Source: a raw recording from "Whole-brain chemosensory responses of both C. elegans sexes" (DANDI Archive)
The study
Adult C. elegans hermaphrodites and males (NeuroPAL strain with GCaMP6s in all neuronal nuclei) are held in a U-shaped microfluidic trap, with head and tail in one field. Food, pheromone, odour, salt, osmotic and toxic cues flow past the nose in random order, each for 15 s followed by 45 s of buffer, to compare chemosensory responses across the brain between the sexes.

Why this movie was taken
It is one recording of many in that collection and was not chosen for what it shows; it may be uneventful. One adult male (20220701_m3) gets isoamyl alcohol 1:100, a strong odour, from 15.4 to 30.5 s, its first presentation in this recording; buffer flows before and after. Left panel: whole field, head on the right (nose up), tail on the left, mid-body out of view; green is GCaMP6s in neuronal nuclei (brighter means more calcium), magenta a calcium-insensitive red nuclear marker. Small specks along the body can be gut autofluorescence. Right panel: the same head enlarged 2x, GCaMP6s alone in gray. 160 frames, 0 to 59.77 s, about 0.38 s apart; 0.4 µm per pixel (left panel). Each frame is a maximum projection of 23 smoothed spinning-disk confocal planes, so depth is lost and nuclei can overlap. Contrast is fixed; motion and bleaching are uncorrected; the picture may be rotated or mirrored.

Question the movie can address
Does GCaMP6s brightness change in any head or tail nuclei before, during or after the odour, and if so where and when?

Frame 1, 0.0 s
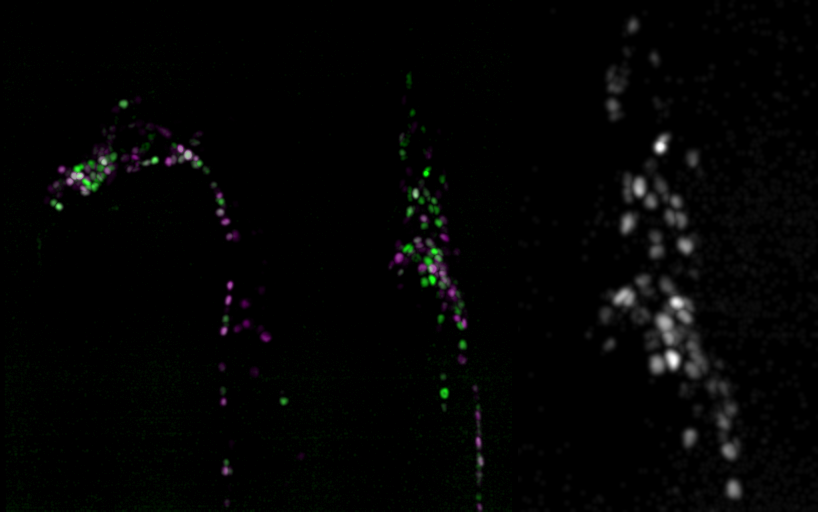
The nervous system of this adult male is being read at its two ends, the brain around the pharynx and the enlarged male tail ganglia, linked by the ventral nerve cord. An adult male has nearly 390 neurons, many of the male-specific ones packed in the tail for mating. When a neuron depolarises, calcium enters through voltage-gated channels and reaches the nucleus, where GCaMP6s reports it with a slow, smoothed signal.

Odour reaches the ciliated endings of amphid neurons at the nose tip, whose cell bodies lie further back near the nerve ring. In other work, isoamyl alcohol at this strength hyperpolarises AWC and AWB, which rebound on odour removal, while it depolarises AWA and the avoidance neuron ASH (PMC8600271). Interneurons and motor neurons combine these inputs, and sex may alter the outcome.

The animal is now in buffer, before its first odour pulse in this recording. GCaMP6s is already uneven: a few nuclei in the anterior head and ring ganglia, and a cluster in the tail, outshine their neighbours, while many cord nuclei show mostly the red marker. One frame cannot separate high calcium from high reporter expression, and without cell identities I cannot name these neurons; later changes against this baseline, checked against the marker in the same nuclei, will be the test.

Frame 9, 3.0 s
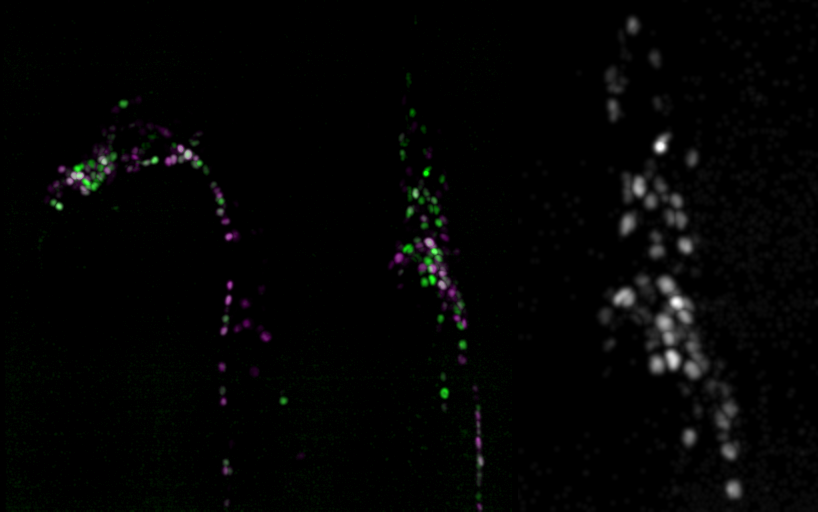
The male's brain shows no secure calcium change in these first 3 s of buffer, although several nuclei change brightness. One nucleus at the front edge of the main ring-ganglion cluster gains GCaMP6s signal from about 1.1 s and is more than twice as bright by 3.0 s, and one at the rear of the cluster brightens less. The calcium-insensitive marker rises at least as much in both, two- to threefold. A faint nucleus on the cluster's outer flank fades, again with its marker. A marker blind to calcium cannot report depolarisation, so these nuclei are moving into or out of the sampled depth rather than switching state.

The same thing happens far from the brain: two nuclei in the cord near the tail roughly double in both signals over the same seconds, while another cord nucleus fades in both. Head and tail changing together means that the animal, or the focal plane, is shifting in depth or rolling slightly. Nuclei that keep a steady marker, and the bright tail ganglia, show no clear change. Any odour response must therefore be judged against the marker, not against GCaMP6s alone.

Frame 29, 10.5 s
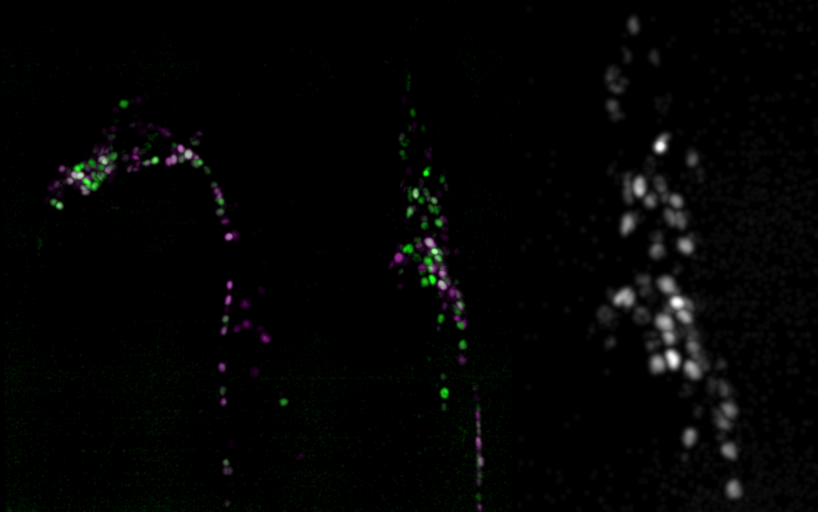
The male's brain shows no calcium event that can be separated from movement between 3.0 and 10.5 s, still in buffer about 5 s before the odour. The front-edge ring-ganglion nucleus stays bright, but its marker stays high too, so the animal has probably just settled at a new depth; continued depolarisation need not be involved. The brightest nuclei at the middle and rear of the cluster also hold their signal.

A slower drift goes on beneath this. Nuclei where the ring ganglia run into the cord keep brightening in both GCaMP6s and marker, while an interior nucleus ahead of the cluster loses about two fifths of its GCaMP6s and half of its marker. One nucleus in the cord near the tail brightens in both signals and a neighbour fades in both. Within the plane of the image the head moves by less than a tenth of a micrometre, so the animal is well held sideways, but not in depth. The bright tail ganglia show no clear change. The steady nuclei give the useful baseline for judging the odour response.

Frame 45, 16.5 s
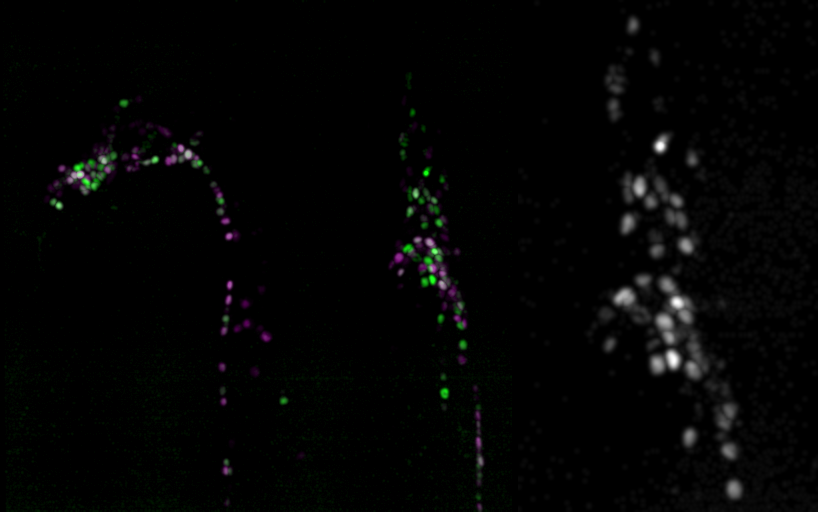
Two more nuclei in the male's head brighten before the odour, but movement rather than calcium explains them. One at the front edge of the ring-ganglion cluster and a small one on its outer flank are faint until about 12.4 s, brighter at 13.5 s and roughly doubled at 16.5 s. Their calcium-insensitive marker rises five- to eightfold from its low near 12 s, far more than GCaMP6s, so the nuclei are entering the sampled depth. Two diffuse structures behind the ganglia that carry only marker-channel signal also appear from about 11 to 16 s, another sign that tissue is moving through the plane. The first front-edge nucleus begins to fade in both signals from about 15 s.

Isoamyl alcohol has been on for only about 1 s, and no head nucleus shows a clear step yet. That does not rule out a response: fluid delivery and slow nuclear GCaMP6s could delay it, and suppression of a neuron would fade only gradually. The bright tail ganglia show no clear change. Because the animal starts to shift around the time of the flow switch, odour timing alone will not identify a response; GCaMP6s must change without its marker.

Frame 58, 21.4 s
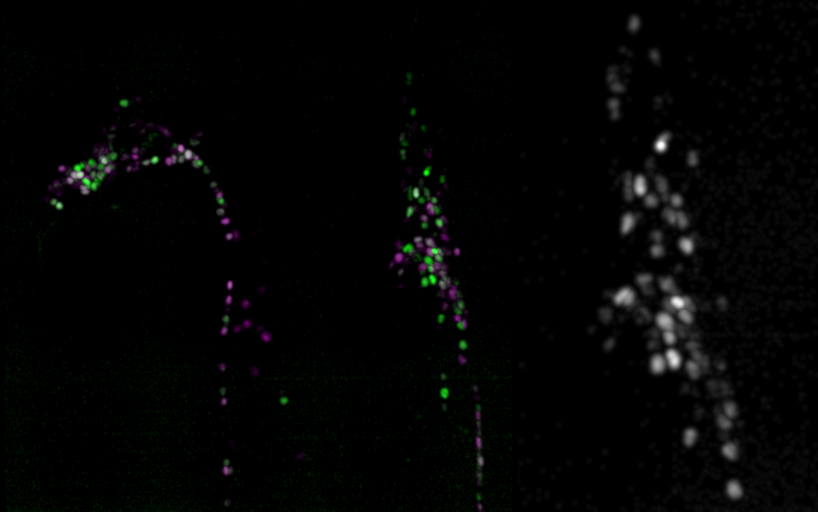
One neuron at the rear of the male's ring ganglia may be responding to isoamyl alcohol. Its nucleus, beside the brightest rear nucleus, gains about 12% in GCaMP6s between roughly 16 and 17.5 s, some 1 to 2 s after odour onset, and holds that level to 21.4 s. Its marker has not yet risen at 16.4 to 17.5 s, and its bright neighbour does not gain, so a small calcium rise is plausible. The direction is that of AWA or ASH in other work (PMC8600271), but the cell is unidentified and a downstream neuron would look the same. The marker there does climb by about a quarter from 18 s, so the later part of the plateau is less secure.

The larger changes are movement. The outer-flank nucleus that brightened before the odour fades, mostly by 18.8 s, the front-edge and rear nuclei fade gradually, and a nearly silent nucleus on the opposite flank becomes visible. All change with their marker, which more than doubles in the last of these. Cord nuclei near the tail shift in the same way.

Most bright ring nuclei and the bright tail ganglia keep their signal, so there is no broad, synchronous response.

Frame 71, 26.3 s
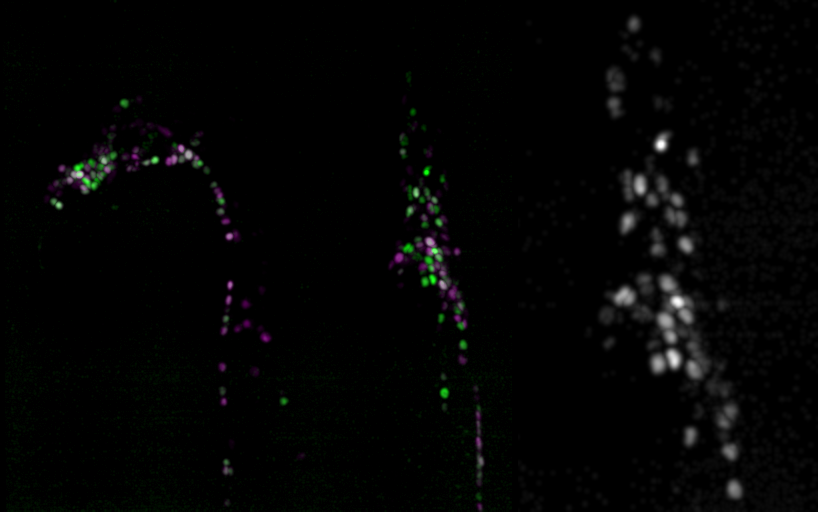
The candidate odour-responsive neuron at the rear of the male's ring ganglia still holds its small GCaMP6s gain, about 11% above its level before the odour, at 26.3 s. Its marker has meanwhile fallen back from about 30% to about 10% above baseline without GCaMP6s following, which weakens a purely mechanical explanation. A sustained rise would mean continued depolarisation while the odour is present, but the gain is small and the cell is unidentified.

Two brighter changes are not good evidence of activity. A nucleus at the front edge of the cluster and one at its rear margin brighten from about 24 s by more than half, and the marker about doubles in both. A nucleus in the cord near the tail brightens over the same seconds, also in both signals. Slowly building circuit input is therefore not needed to explain the rise: the animal or the focal plane is moving back towards the depth it had before the odour.

The faint opposite-flank nucleus loses some of its gain, together with its marker. Most other bright nuclei and the bright tail ganglia show no clear change. Odour removal, at 30.5 s, is the next test.

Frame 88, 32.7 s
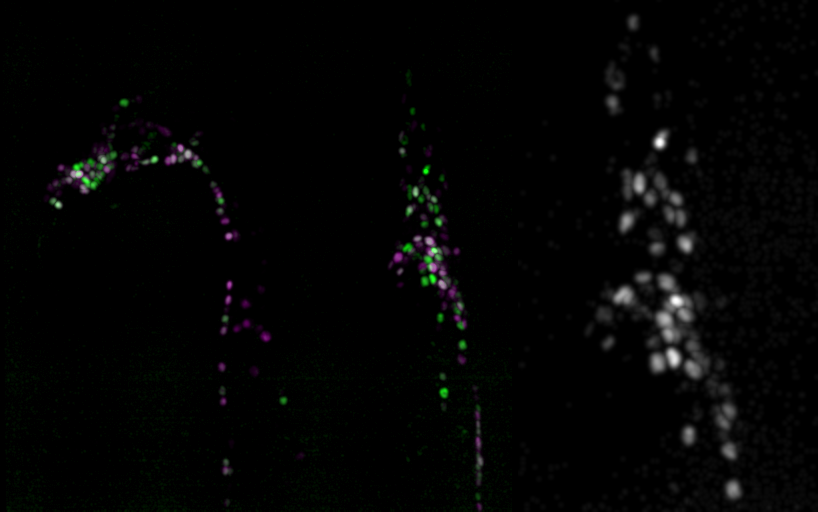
The candidate neuron at the rear of the male's ring ganglia loses its extra GCaMP6s signal as the odour ends. Its gain had slipped to about 6% in the last 3 s of isoamyl alcohol and is gone by about 31 s, within a second of the switch to buffer at 30.5 s. A neuron driven by the odour would do this, although nuclear GCaMP6s usually clears more slowly and a small marker decline accompanies the fall. With one presentation it stays a candidate.

No neuron shows a convincing OFF response. One dim nucleus at the front edge of the cluster is clearly brighter by 32.7 s, and the outer-flank nucleus doubles from about 29.3 s. The marker rises about fivefold in the first and threefold in the second, so both are coming into the sampled depth; neither is evidence for AWC. Other interior nuclei change their marker without changing GCaMP6s. A sideways step of about 0.2 µm in both head and tail at 32.3 to 32.7 s confirms that the whole animal or the stage moved just then.

The brightest ring nuclei hold their signal, and the bright tail ganglia show no clear change.

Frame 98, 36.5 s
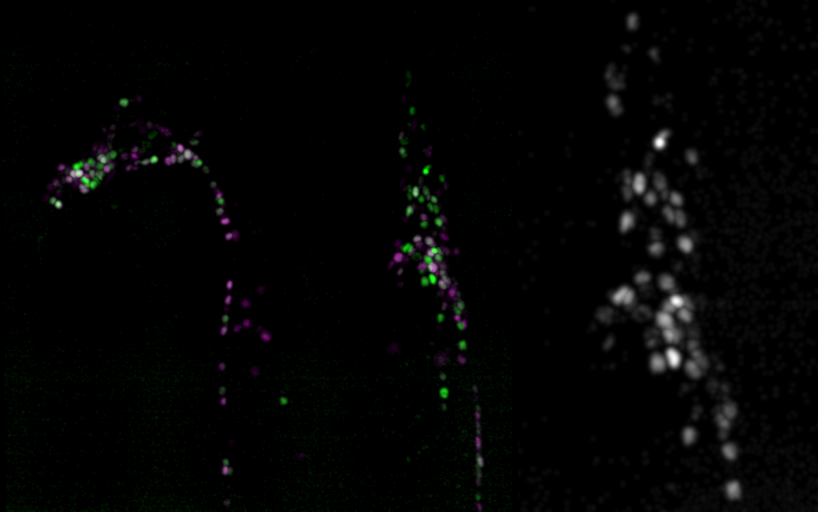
The male's brain gives no OFF response that stands apart from movement 2 to 6 s after odour removal. The candidate odour neuron at the rear of the cluster stays at its level from before the odour, although its marker is slightly higher, so its small gain has not returned.

The outer-flank nucleus that began rising at about 29.3 s is losing its signal, and the first front-edge nucleus drops by about a third. The marker falls with both by a similar fraction, so they are leaving the sampled depth; calcium clearance is not needed. Between the flank and the main cluster, a faint interior nucleus becomes more visible from about 33.5 s while its marker rises by about three quarters. The two diffuse marker-only structures behind the ganglia appear from about 34.6 s, as they did at 11 to 16 s in buffer, so the tissue has moved back through a similar position. Nuclei in the cord near the tail fade or brighten in both signals at the same time, which makes a shift of the whole animal likelier than activity in particular neurons.

The brightest ring nuclei and the bright tail ganglia hold their signal.

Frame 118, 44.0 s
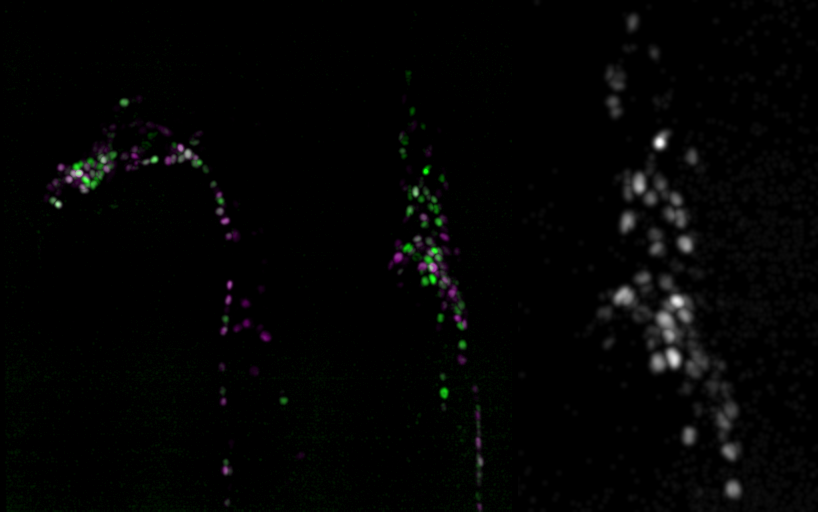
The male's brain shows no calcium decline that can be separated from movement 6 to 14 s after odour removal, and no clear new rise. One nucleus at the front edge of the main ring-ganglion cluster fades from about 37 s and is clearly dimmer by 41 to 44 s, but its marker halves over the same time. The bright nucleus just behind it keeps most of its GCaMP6s signal although its own marker also falls. This is what nuclei at different depths do when the animal or the focal plane drifts, so the fade is not evidence for a decaying OFF response.

A nucleus in the small group near the nose and those on the outer flank also dim along with their marker. The diffuse marker-only structures behind the ganglia disappear by about 39 to 40 s. In the cord near the tail, the nuclei that rose and fell with the front-edge nucleus earlier fade with it again, in both signals; a depth change shared by head and tail explains this better than linked neural activity.

The brightest ring nuclei persist, and the bright tail ganglia show no clear response.

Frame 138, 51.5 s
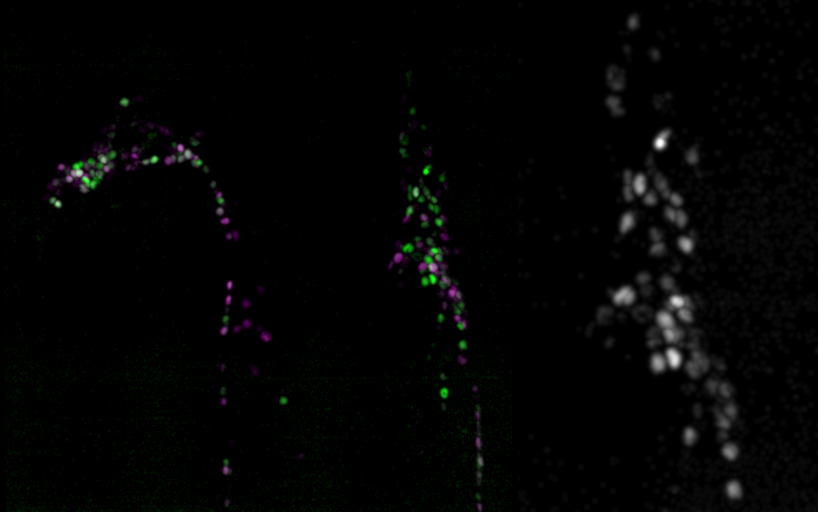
The male's brain and tail ganglia show no late response 14 to 21 s after odour removal. The brightest ring-ganglion nuclei and the bright nucleus nearer the nose keep their GCaMP6s signal, so those neurons either hold steady calcium or simply have a high baseline signal. The front-edge nucleus that was fading dims a little further, while its marker halves again; it is drifting out of the sampled depth, so its loss says nothing about calcium settling.

Just behind the ring, where the head ganglia run into the ventral cord, a few faint nuclei become clearer from about 47.7 s and stay so. In one, GCaMP6s about doubles while the marker rises fourfold; in another both rise by about half. Activity in motor neurons or interneurons is therefore not needed: these nuclei are moving into view as the front-edge ones leave, and faint flank and interior nuclei now appear as hollow rings. Starting some 17 s after the switch, the change would in any case be poor evidence for an OFF response. The bright tail ganglia show no clear change.

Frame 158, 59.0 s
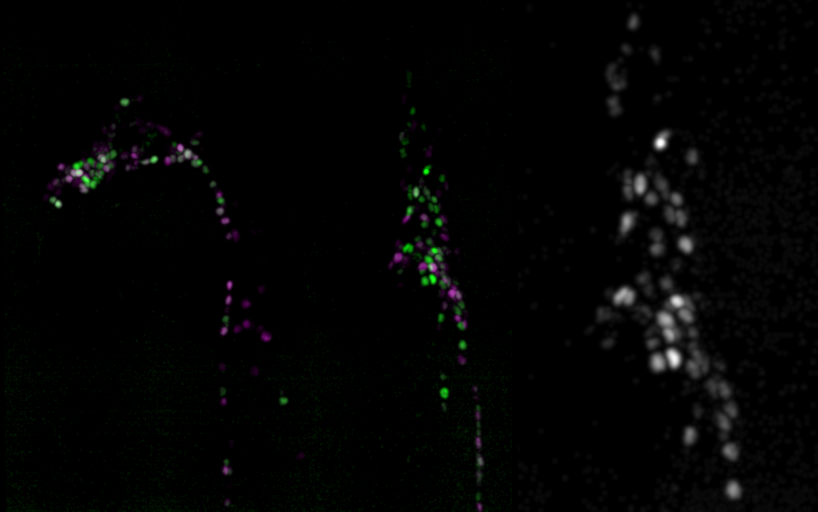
The male's nervous system ends the recording in nearly the state it held at 51.5 s, with no calcium change that stands apart from movement 21 to 28.5 s after odour removal. The bright ring-ganglion nuclei and the one nearer the nose keep their GCaMP6s signal apart from a loss of a few per cent, which bleaching can explain. The faint nuclei just behind the ring still brighten by about a quarter, and their marker rises with them, so the slow depth drift continues. The bright tail ganglia hold steady, giving no sign of a delayed response there.

Across the minute, the conspicuous brightness changes in the head and cord are shared by the calcium-insensitive marker and run in parallel at the two ends of the animal, so they report movement in depth. One neuron at the rear of the ring ganglia is the exception: it gained about 12% soon after odour onset and returned to baseline within about a second of removal. One small change in one presentation cannot secure an odour response; repeated presentations, single-plane traces normalised to the marker and NeuroPAL identities would be needed.

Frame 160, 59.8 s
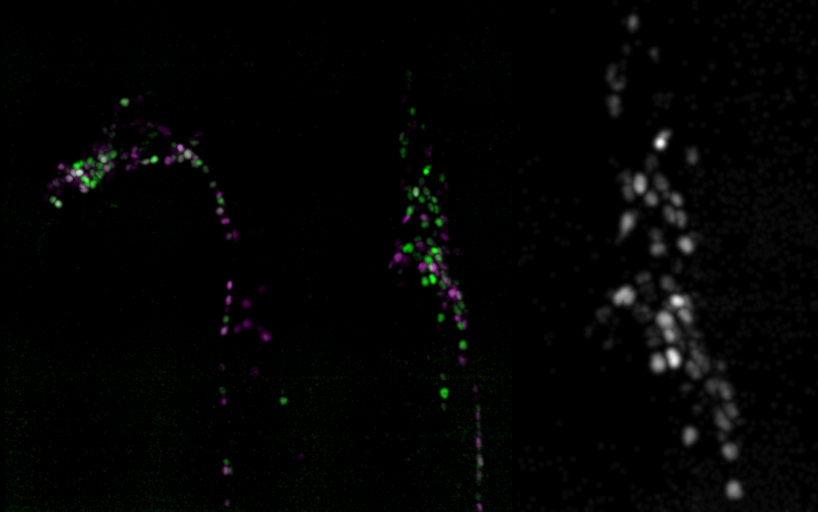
The male's nervous system does not visibly change state in these last 0.8 s, some 29 s after odour removal. The brightest ring-ganglion nuclei, the bright nucleus nearer the nose, the tail ganglia and the ventral cord all keep their GCaMP6s signal.

Among the faint nuclei, a few look slightly dimmer and others slightly clearer, but these differences are no larger than the usual flicker over the same interval, and nuclear GCaMP6s is too slow for so short a time to show much decay.

The conclusion at 59.0 s therefore stands: most brightness changes during the minute came with the calcium-insensitive marker and reflect movement in depth, and only one small gain, in a neuron at the rear of the ring ganglia, followed the timing of isoamyl alcohol.

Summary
The male's chemosensory neurons sample fluid at the nose and feed the ring interneurons and motor neurons; the tail ganglia serve mating. Nuclear GCaMP6s gives a slow readout of depolarisation, and a calcium-insensitive marker in the same nuclei shows when brightness changes for another reason. Most conspicuous changes have such a reason. Front-edge, rear, flank and cord nuclei brighten and fade several times: from about 1 s and near 13 s in buffer, during the odour (15.4–30.5 s), around its removal, and after 37 s. Each time the marker changes with them, often more strongly, and cord nuclei near the tail follow the same time course as front-edge nuclei in the head. The animal or the focal plane is shifting in depth. The exception is one nucleus at the rear of the ring ganglia: its GCaMP6s rose about 12% by 17.5 s, stayed up until about 27 s, and was back at baseline by about 31 s. The brightest ring nuclei held nearly steady throughout, and the bright tail ganglia showed no clear response.

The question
Partly. GCaMP6s brightness changes in many head nuclei and some cord nuclei, before, during and after odour, but nearly all of it follows the marker and so is not evidence of calcium. The 0.0, 16.5, 32.7, 44.0 and 59.8 s frames show front-edge nuclei coming and going in both signals. One rear ring-ganglion nucleus is brighter in GCaMP6s at 21.4 and 26.3 s than at 10.5 or 36.5 s, with timing that fits the odour and with its marker lagging at onset. It is the best candidate response, an ON response rather than an OFF one. No broad response follows onset or removal, and the bright tail ganglia show none. One presentation, an unidentified cell, overlap and depth shifts prevent firm attribution, and weak or masked responses in other cells cannot be excluded.

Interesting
First, one neuron may be excited for as long as the odour lasts. At this dilution isoamyl alcohol depolarises AWA and ASH in other work (PMC8600271), and a downstream neuron is equally possible. Confidence is low to moderate: the early rise precedes any marker change, but the gain is small and the marker rises later. Repeated pulses with an identified, marker-normalised trace would test it.

Second, what looks like two alternating sets of head neurons is probably one body moving in depth: the marker alternates in the same way, and head and cord nuclei change together. Confidence is high that opposing network states are not needed. Marker correction is a standard guard against this error (PMC9518861); tracking nuclei through the separate planes would settle it.

Third, the flow switch itself may move the animal. Marker changes quicken from about 13 s and again around 30 to 34 s, and a male of the same dataset given only a buffer switch shows a similar shift near onset. Confidence is moderate, since slow worm movement or focal drift could coincide. Buffer-only switches in this same animal would test it.

